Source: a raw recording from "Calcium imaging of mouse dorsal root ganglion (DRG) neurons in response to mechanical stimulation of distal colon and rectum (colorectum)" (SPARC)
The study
The authors image mouse dorsal root ganglia (DRG) kept ex vivo and still connected to the colorectum, to characterize how colorectal sensory neurons respond to mechanical and chemical stimuli and where they lie in the thoracolumbar and lumbosacral DRG.

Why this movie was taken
It is one of many recordings across animals, ganglia and stimuli, and was not chosen for what it shows. It is the T12 ganglion of mouse 20200123 (female, 16.7 weeks, saline group). VGLUT2 sensory neurons express GCaMP6f (brighter when calcium rises); widefield. The stimulus, read from the file name, is probably graded colorectal distension (steps from 15 to 60 mmHg); onset times are not recorded. Only a small share of a ganglion's neurons serve the colon. Top panel: fluorescence as deposited, reduced in size. Bottom panel: same field, aligned, showing each spot's rise over its baseline relative to its surroundings (black none, white 4%), lightly smoothed in space and time; it hides field-wide changes, and movement, focus shifts, debris or dust can light it up. 175 frames, 0 to 34.8 s, one kept in 12 of 2100, so brief events can be missed. Scale not recorded; the record's pixel size and frame rate do not fit this file.

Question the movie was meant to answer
Do any neurons in this ganglion change calcium during the recording, and if so, which, when and how often?

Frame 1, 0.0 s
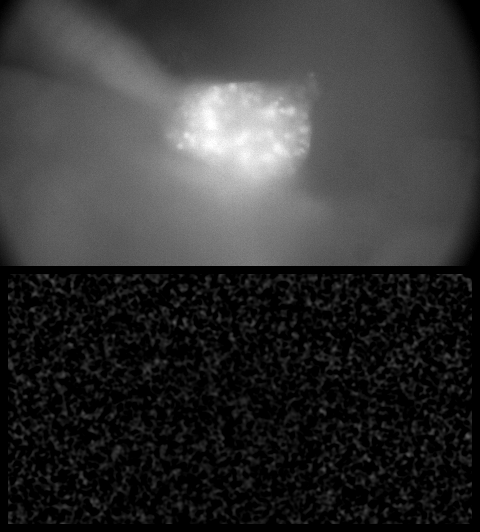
The T12 ganglion houses the cell bodies of sensory neurons, each with one axon that splits into a branch to the periphery and a branch to the spinal cord. A few probably innervate the colorectum; the others serve skin, muscle and other viscera. In colonic afferents, stretch of the gut wall opens mechanosensitive channels in the endings, and spikes travel along the axon and can invade the soma, where voltage-gated channels admit calcium. GCaMP6f binds that calcium and brightens, rising within tens to hundreds of milliseconds and fading more slowly. If the gut is distended in steps, as the file name suggests, low-threshold afferents should respond early and high-threshold ones only at greater pressures.

At present the ganglion appears quiet. Its VGLUT2 neurons already glow as packed, rounded somata, most distinct near the ganglion's margins, and a dimmer cord, probably a root or the spinal nerve, joins one end. This resting glow reflects reporter level, resting calcium and out-of-focus light from deeper cells, so a bright soma need not be firing. The baseline-corrected view shows only weak speckle, equally present outside the ganglion, with no soma-sized rise standing out. One frame cannot exclude steady firing already included in the baseline.

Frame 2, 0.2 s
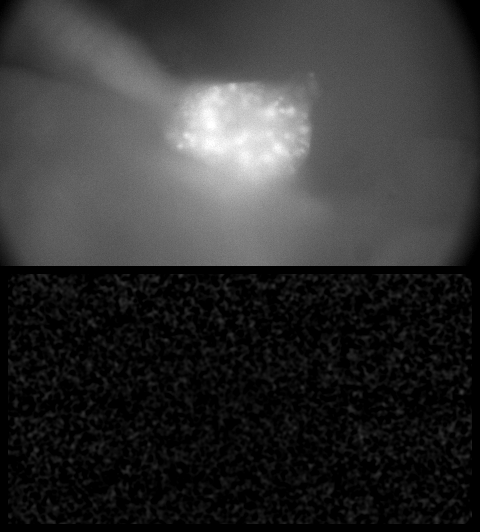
The ganglion's neurons remain quiet over these 0.2 s: no soma brightens above its own baseline, and the resting GCaMP6f pattern of packed cell bodies is unchanged. The faint speckle in the baseline-corrected view has rearranged and weakened slightly both inside and outside the ganglion, as camera noise would, whereas a calcium rise should stay fixed on one soma and outlast a single frame.

GCaMP6f can begin to brighten within this interval, so a strong burst invading a visible soma would probably have started to show. A single spike in a deep or out-of-focus neuron might not, because the glow of its neighbours dilutes a small change. The silence fits a period before distension, or a pressure too low to recruit the few colonic afferents here, but without a recorded onset the two cannot be told apart.

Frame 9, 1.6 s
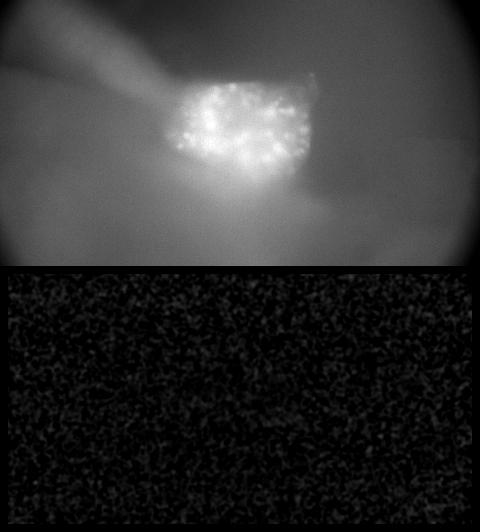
The T12 neurons stay quiet through 1.6 s: no soma rises above its baseline and holds there, and the speckle in the baseline-corrected view keeps rearranging, as strong outside the ganglion as over it. This silence says more than the earlier one. In the same kind of ganglion preparation, a single spike usually raises somatic GCaMP6f by more than 3%, and the signal takes 1 to 2 s to return (PMC6513768), so even one spike in a sharply focused soma should have stayed up across several of these frames. Deep or blurred neurons, whose change is diluted by their neighbours' glow, could still fire a spike or two unseen.

Quiet is the expected resting state. In other preparations, most uninjured sensory neurons fire little without a stimulus, because their somata sit near a stable resting potential and spikes normally start at the peripheral endings. Probably the colon is not yet distended, or the pressure is below the threshold of any afferents with visible somata here.

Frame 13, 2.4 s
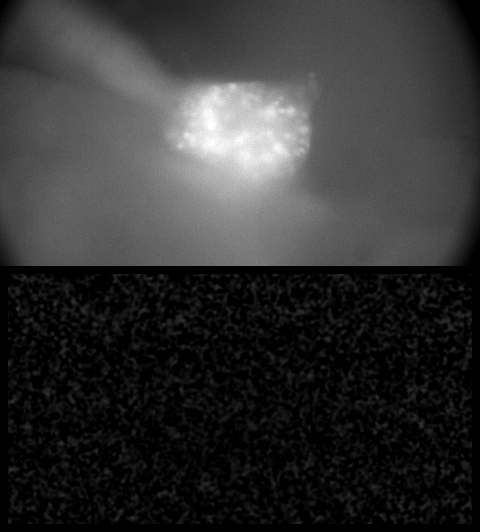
The T12 neurons remain quiet from 1.6 to 2.4 s. No soma brightens above its baseline and stays bright across successive frames, and the speckle in the baseline-corrected view is no stronger over the ganglion than over the surrounding tissue, so it still reads as noise.

The silence now covers all the sampled moments of the first 2.4 s, which argues against any visible neuron firing in repeated strong bursts within that time. It does not exclude slow, regular firing. If spikes arrive faster than GCaMP6f decays, somatic calcium settles at a raised plateau, which the baseline correction would remove. The simplest reading is still that colonic afferents with visible somata, if there are any, are not being driven above threshold, probably because distension has not begun or is still weak.

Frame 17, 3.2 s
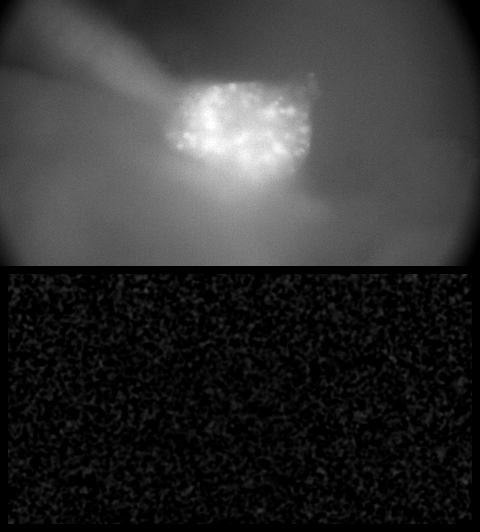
The T12 neurons stay quiet from 2.4 to 3.2 s. No soma brightens above its baseline and holds, and the speckle in the baseline-corrected view is, if anything, fainter over the ganglion than around it, as expected where brighter tissue gives proportionally less photon noise. A sustained rise of a few percent in one visible soma should therefore have stood out.

The silence still does not show that the colonic endings are idle. The soma sits on a short side branch off the main axon, so a spike can travel from the gut toward the spinal cord without fully invading it, and in other work some spikes fail at this junction. A sparsely firing afferent could thus admit too little somatic calcium for GCaMP6f to report. Absent or subthreshold distension remains the simpler explanation.

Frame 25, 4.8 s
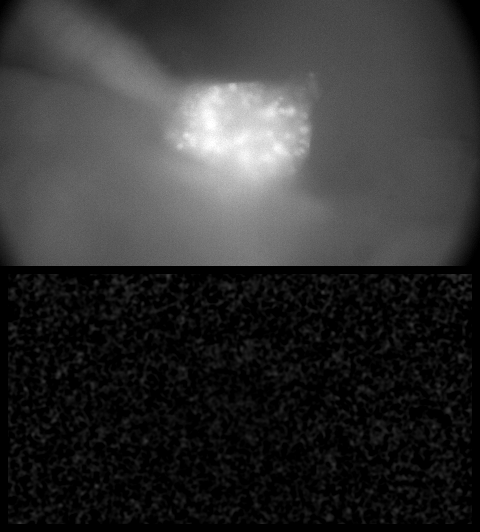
The T12 neurons stay quiet from 3.2 to 4.8 s: no soma rises above its baseline and holds, and the strongest flicker lies largely beyond the ganglion, where it shifts from moment to moment as noise does.

The stretch also says something about brief responders. Some colonic afferents adapt quickly, firing mainly while the wall is being stretched. Even so, a strong burst would probably leave its soma bright for several hundred milliseconds, because calcium must be pumped out and GCaMP6f must release it, so most such bursts should have been caught in at least one sampled frame. None appears, although a few spikes, or a burst in a deep cell, could still be missed.

The ganglion also holds its position and focus, with no bright rims at its margins, so movement is probably not hiding a response. Absent or subthreshold distension remains the likeliest reading.

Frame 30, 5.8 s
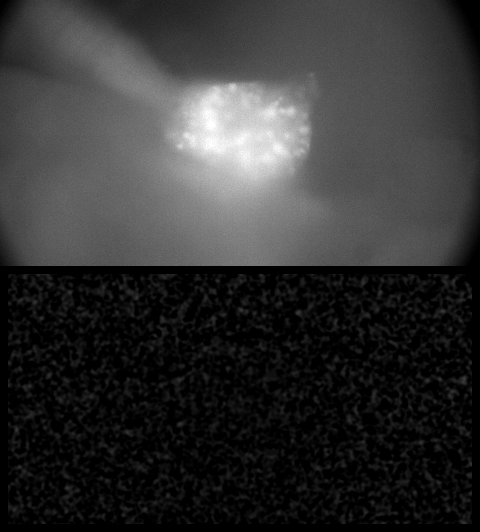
The T12 neurons show no convincing calcium response from 4.8 to 5.8 s, although the colon is probably being distended for the first time. The whole ganglion shifts at about 5 s by roughly 1% of a soma's width. A similar nudge at nearly the same moment occurs in another recording of this ganglion under the same stimulus, but not in one with fluid flow instead, so it is probably the gut's stretch transmitted through the attached nerves and tissue.

The nudge also explains the faint patch that lingers along one margin near a bright soma and has faded into the speckle by 5.8 s. It has no clear cell outline, barely exceeds the surrounding flicker and follows the ganglion's small movements, as expected where a steep brightness edge slides. I would not count it as firing.

The other visible somata keep their resting GCaMP6f pattern. If this is a first, low-pressure step, it recruits no visible low-threshold afferent at its start, although colonic neurons are few here.

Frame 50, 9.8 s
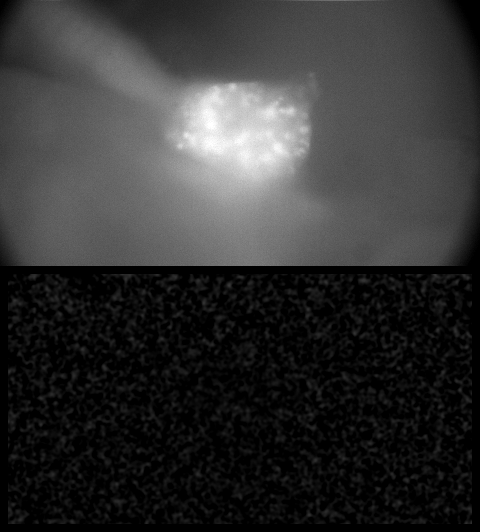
The T12 neurons stay quiet from 5.8 to 9.8 s while the ganglion holds its slight shift and then starts to slide back near 9.6 s. The hold lasts about 5 s, as long as the pressure steps used in a published colorectal preparation of this kind (PMC6513768), so the colon was probably distended throughout. No soma brightens above its baseline and holds, and the baseline-corrected view keeps only shifting speckle, weakest over the ganglion, with faint margin flicker that never takes a cell's shape.

This is a fair test for sustained responders. Slowly adapting colonic afferents keep firing while the wall stays stretched, so one driven here with a visible soma should have held its GCaMP6f signal up; a rise of half a percent would have stood out. The silence also bears on the preparation's health: in other work, injured sensory neurons can fire spontaneously, and dissection cuts many axons, yet no visible soma shows obvious bursts. A pressure below threshold, or no conducting colonic soma in view, now fits better than an undistended colon.

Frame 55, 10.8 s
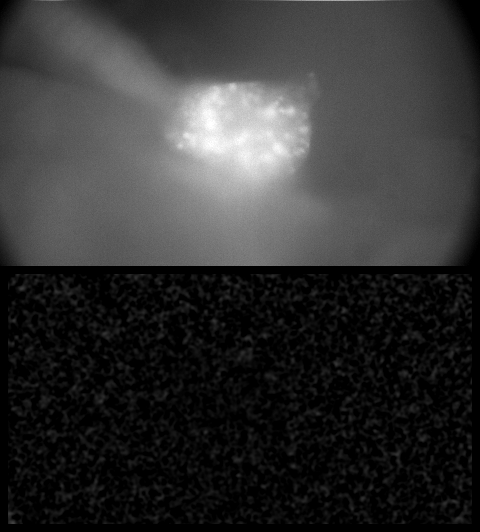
The T12 neurons show no clear calcium response from 9.8 to 10.8 s, as the ganglion finishes sliding back toward its earlier position, probably because the colon's first pressure step is released. No soma brightens above its baseline and holds, and most of the speckle still rearranges from moment to moment, at least as strong beyond the ganglion as over it. A faint, diffuse patch lies at the ganglion's margin close to a bright soma at both 9.8 and 10.8 s, but it barely exceeds the surrounding flicker and has no cell outline.

If a neuron caused it, the rise would be very small, perhaps a few spikes in a cell blurred by overlying tissue. Because it lies on a steep brightness edge while the ganglion moves, a slight shift is the likelier cause, and I would not count it as firing. No afferents are recruited together by the release, although some endings can answer a change in wall tension rather than its level.

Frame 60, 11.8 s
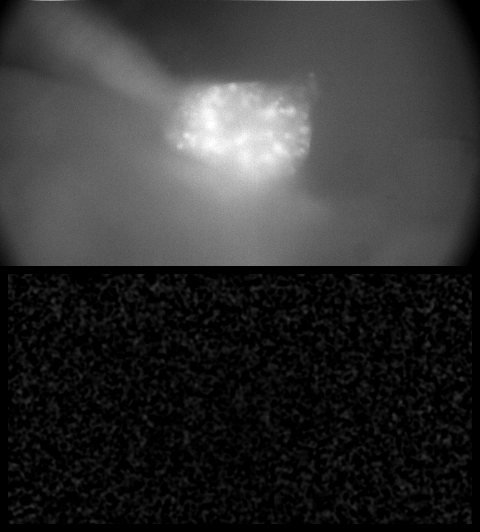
The T12 neurons stay quiet from 10.8 to 11.8 s even though a second distension step probably begins: the ganglion shifts again at about 11.4 s, in the same direction and by about the same tiny amount as at the first. No soma brightens above its baseline and holds, and the speckle over the ganglion is again no stronger than that around it. The faint patch beside the bright marginal soma is no longer distinguishable by 11.8 s, and no compact, cell-shaped rise has replaced it.

The start of a step is when rapidly adapting endings fire most, because they follow the speed of stretch. A burst of that kind in a visible soma should have begun to show by now, so none was probably driven strongly. A colonic neuron that is deep, blurred, or not present in this small sample could still be responding.

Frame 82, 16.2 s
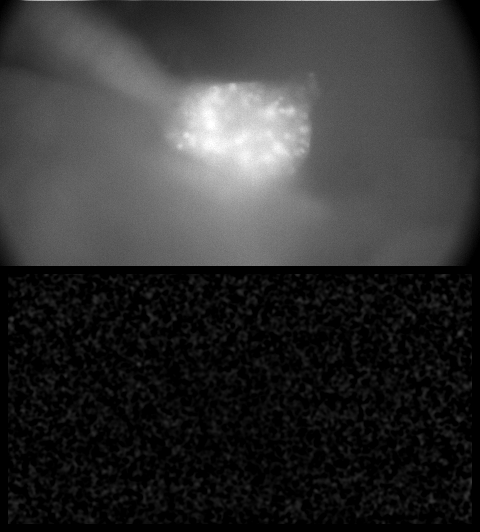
The T12 neurons show no clear calcium response from 11.8 to 16.2 s, while the ganglion holds its second shift for about 5 s and begins to return near 16 s. No soma brightens above its baseline and holds, and the speckle keeps rearranging, generally weaker over the ganglion than around it. At 15.4 s one small spot at the ganglion's margin, near a visible soma, stands slightly above the flicker, but it is gone by 16.2 s. Flicker at that margin rises and falls with the ganglion's slight movements, so I would not count it as firing.

If distension is rising in steps, two have probably now passed without recruiting a visible neuron. That leaves afferents with higher thresholds, lost conduction from the gut or, quite plausibly at T12, no colonic soma among those in view. Only a later response locked to a step would favour the first.

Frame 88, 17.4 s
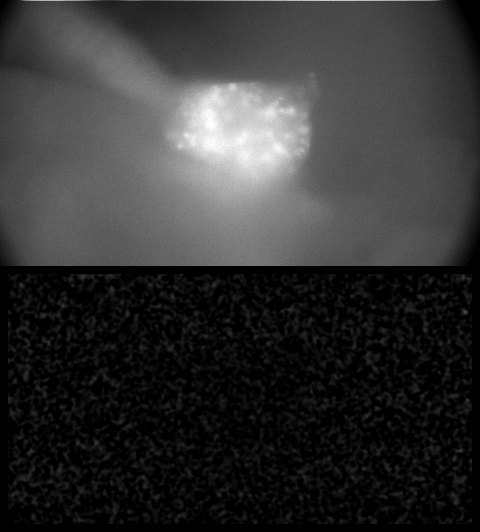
The T12 neurons stay quiet from 16.2 to 17.4 s: no soma brightens above its baseline and holds, and the faint speckle is again weakest over the ganglion. The ganglion rests near its unshifted position, so this is probably the pause after the second pressure step. The marginal spot seen at 15.4 s does not return, so it gains no support as a firing neuron.

The ganglion's level may contribute to the silence. In other mouse work, colonic afferents reaching thoracolumbar ganglia through the splanchnic nerves include many endings in the serosa and mesentery, and fewer low-threshold, stretch-sensitive endings in the muscle than those reaching lumbosacral ganglia through the pelvic nerve (PMC6288476). Modest distension could therefore excite few T12 neurons, which would fit two steps without a visible responder. This remains a guess, because neither the pressure nor the identity of any colonic soma is visible here.

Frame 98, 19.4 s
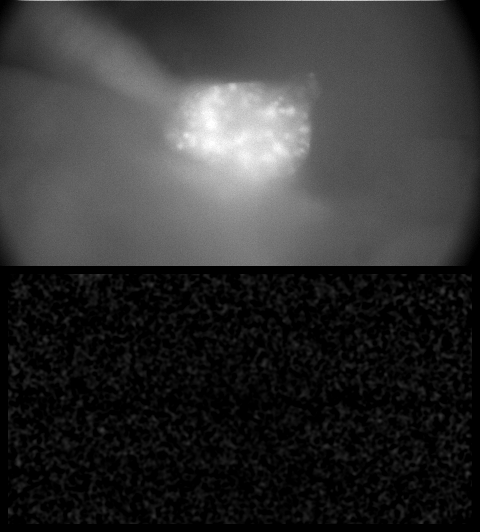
The T12 neurons stay quiet from 17.4 to 19.4 s, although the ganglion is nudged again at about 17.6 s, probably by a third distension step. No soma brightens above its baseline and holds, and the speckle keeps rearranging, again weakest over the ganglion. The marginal sites that flickered earlier show nothing now.

Much of this silence is expected whatever the gut is doing. Most somata here belong to neurons serving skin, muscle or other viscera, whose peripheral endings were probably cut away or left unstimulated in this preparation, so colonic stretch should not excite them. Only the few colonic afferents could report it. The quiet of the whole population does argue against a general disturbance, such as damage or potassium release depolarizing many cells. The resting GCaMP6f glow shows no ganglion-wide rise that the baseline correction might have hidden; it drifts down slightly, probably by bleaching.

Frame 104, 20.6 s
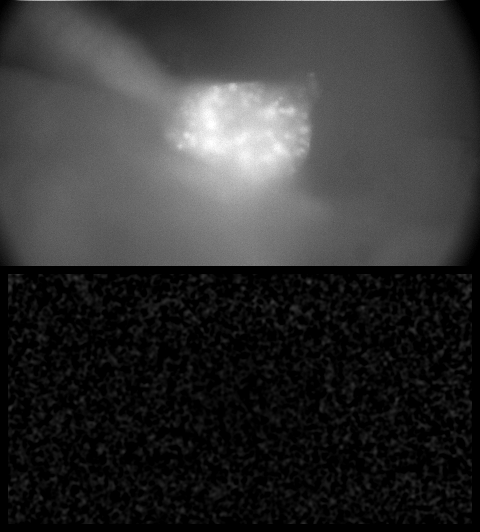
The T12 neurons stay quiet from 19.4 to 20.6 s. No soma brightens above its baseline and holds, the resting GCaMP6f pattern is unchanged, and the speckle keeps rearranging without settling on any cell, again weakest over the ganglion. The ganglion keeps the slight shift it took near 17.6 s, so the colon is probably still distended.

Even a colonic neuron in view need not answer stretch. In other mouse work, about a third of splanchnic colonic afferents are mechanically insensitive, and some begin to respond to force only after inflammatory mediators sensitize their endings (PMC6288476). This animal belongs to the saline group, probably a control without induced inflammation, so any such afferents here would be expected to stay silent during distension. That is a guess about unseen cells. The frames show only that no visible soma is being driven strongly.

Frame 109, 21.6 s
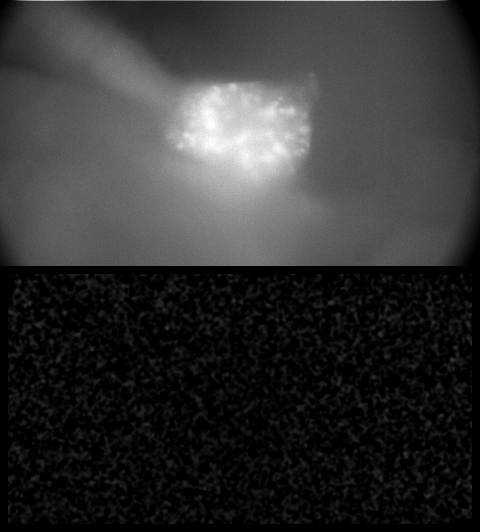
The T12 neurons stay quiet from 20.6 to 21.6 s: no soma brightens above its baseline and holds, the resting GCaMP6f pattern is unchanged, and the weak speckle rearranges between sampled moments without settling on any cell.

No neighbouring somata brighten together either. Satellite glia wrap each sensory soma, and in mice with colonic inflammation the gap-junction coupling between glial envelopes increases, dye coupling between neurons becomes more common, and the neurons become hyperexcitable (PMC4602093). The absence of active clusters fits a saline-group ganglion. It is weak evidence, though, because coupling shows only when at least one neuron fires, and no visible neuron clearly has. Subthreshold pressure, lost conduction from the gut or no colonic soma in view still explain the silence equally well.

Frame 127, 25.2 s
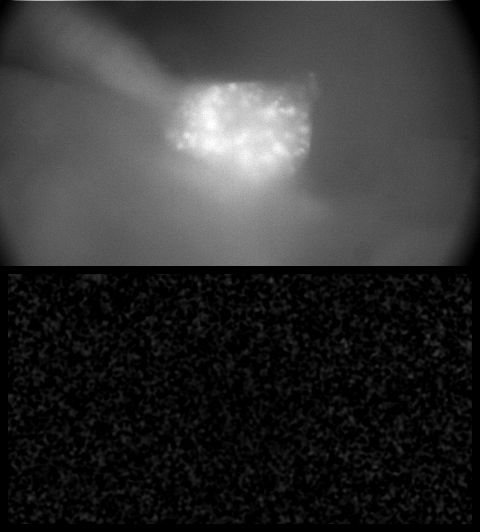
The T12 neurons stay quiet from 21.6 to 25.2 s, across the end of one probable distension step and the start of the next: the ganglion slides back at about 22.8 s and is nudged again at about 24.2 s. No soma brightens above its baseline and holds, the resting GCaMP6f pattern is unchanged, and the few slightly brighter specks at 25.2 s lie well beyond the ganglion, where no somata are visible.

The third step therefore recruits no visible slowly adapting afferent. It also bears on the gut's own activity. In other work, contractions of colonic muscle can excite stretch- and tension-sensitive endings even without imposed distension, but no visible neuron reports such an input here. One limit remains: the steady pattern of glow shows that the somata contain reporter, not that their axons still conduct spikes from the gut. Lost conduction cannot be separated from subthreshold distension, or from having no colonic soma in view.

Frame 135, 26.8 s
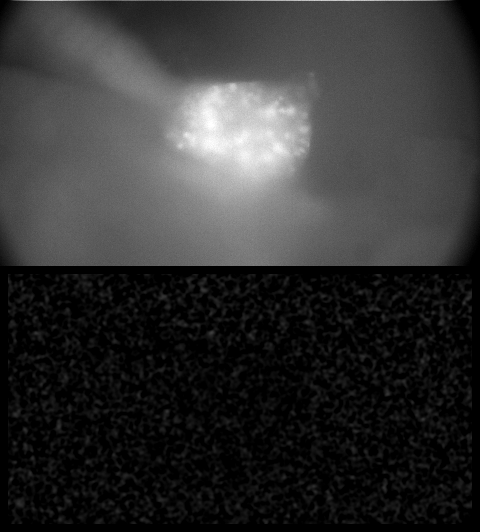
The T12 neurons stay quiet from 25.2 to 26.8 s. No soma brightens above its baseline and holds, the resting GCaMP6f pattern is unchanged, and the speckle rearranges from moment to moment without settling on a cell. The ganglion stays in its shifted position, so the colon is probably still distended, perhaps at its highest pressure.

Missing reporter is probably not the main reason for the silence. In other mouse work, VGLUT2 is found in nearly all thoracolumbar neurons serving the colorectum (PMC4693284), so a colonic soma here would probably carry GCaMP6f. Visibility is a stronger limit: widefield light resolves mainly the somata near the facing surface, and the diffuse glow over the middle of the ganglion and along one side shows how much signal comes from blurred cells. A responding neuron deep in the ganglion could therefore raise its calcium without adding a distinct spot.

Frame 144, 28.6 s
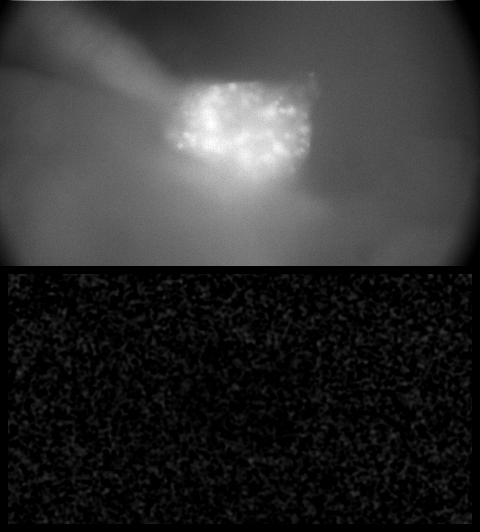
The T12 neurons stay quiet from 26.8 to 28.6 s. No soma brightens above its baseline and holds, the resting GCaMP6f pattern is unchanged, and the speckle stays weakest over the ganglion, with no marginal site flickering again. The ganglion still holds the shift it took at about 24.2 s.

Travel time from the gut does not explain the silence. In other work, mouse colonic afferents conduct in the unmyelinated C-fibre range (PMC6288476). Even a C fibre conducting at roughly half a metre per second would carry a spike over the few centimetres from colon to ganglion in about a tenth of a second, perhaps somewhat longer in a cool bath. More than four seconds into this probable step, a strongly driven colonic soma in view should have responded. A threshold above this pressure, lost conduction, or no colonic soma in view remain possible.

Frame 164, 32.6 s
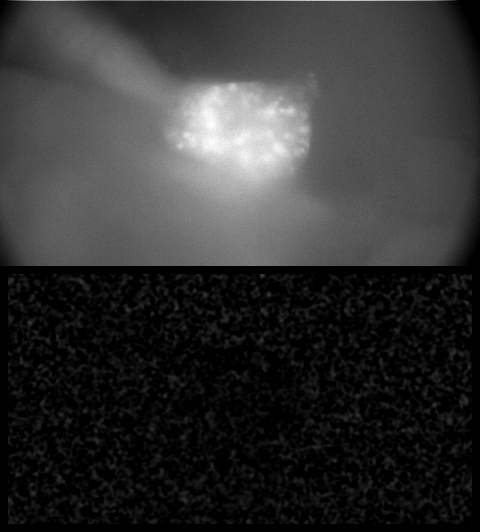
The T12 neurons give no convincing calcium response from 28.6 to 32.6 s, even as the last probable distension step ends. The ganglion slides back at about 29.2 s and stays there. No soma brightens above its baseline and holds, the resting GCaMP6f pattern is unchanged, and the speckle rearranges everywhere, still weakest over the ganglion. From 32.2 to 32.6 s one site toward the cord-joined end averages about 0.2% above its baseline, too little to call a response.

The ganglion has now made four held shifts of about 5 s each, close to 5 to 9.6, 11.4 to 16, 17.6 to 22.8 and 24.2 to 29.2 s. They match the four-step, 5 s distension protocol published for such preparations (PMC6513768), so the labels probably run near true time and the pressure has probably climbed through all its steps. High-threshold afferents should have been the likeliest to join by the fourth. Their absence suggests no responsive colonic soma is clearly in view, or that conduction from the gut was lost, rather than pressures too low.

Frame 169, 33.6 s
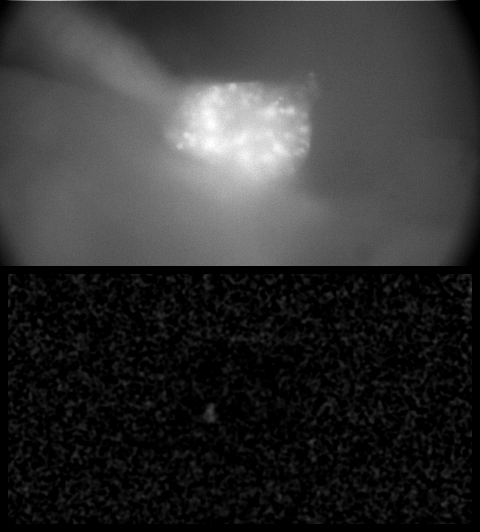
One neuron now gives the first convincing calcium rise of the recording. It lies inside the ganglion, among the bright, blurred somata toward the end joined by the cord. A faint trace at 33.0 s strengthens through 33.2 and 33.4 s and is clear at 33.6 s as a compact spot, well above the speckle. Neighbouring somata do not change, and the ganglion neither moves nor loses focus at this moment, so tissue movement is unlikely.

A rise that builds over several sampled moments suggests repeated spikes, each admitting calcium through voltage-gated channels faster than the soma clears it; temporal smoothing may stretch the onset. The change is only around 1%, probably because out-of-focus glow dilutes it. The spot is about twice as wide as the sharpest somata at the margin, as a blurred soma would be, though two abutting cells are possible.

The timing does not suit a plain response to distension. The last probable step ended near 29.2 s, three to four seconds earlier, far longer than conduction from the gut takes. Spontaneous firing, a non-colonic neuron, or an afferent excited by the colon's own movement after release all remain possible.

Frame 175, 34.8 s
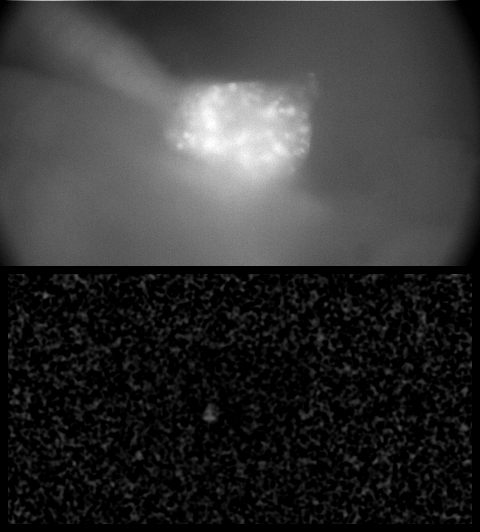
The neuron that began responding at about 33.0 s keeps its calcium raised to the end of the recording. Its GCaMP6f signal stays in the same compact spot through every sampled moment to 34.8 s, at about 1% and without decay, while the rest of the ganglion stays quiet. Speckle strengthens across the whole field in the last frame, probably because temporal smoothing has fewer frames there, so a slight gain in the spot then need not mean more calcium.

In this kind of preparation, the GCaMP6f signal of a single spike returns to baseline within 1 to 2 s (PMC6513768). A level held for well over a second with no sign of falling therefore favours continued spiking, with calcium entry balancing pumping and mitochondrial uptake. Slow clearance after a strong burst remains possible because the recording ends before any fall.

The recording therefore shows one probable responder, active once and late. It stayed flat through all four probable distension steps and began seconds after the last, so a slowly adapting, high-threshold colonic afferent is not the natural reading. Spontaneous or non-colonic activity fits better, though no pressure record settles it.

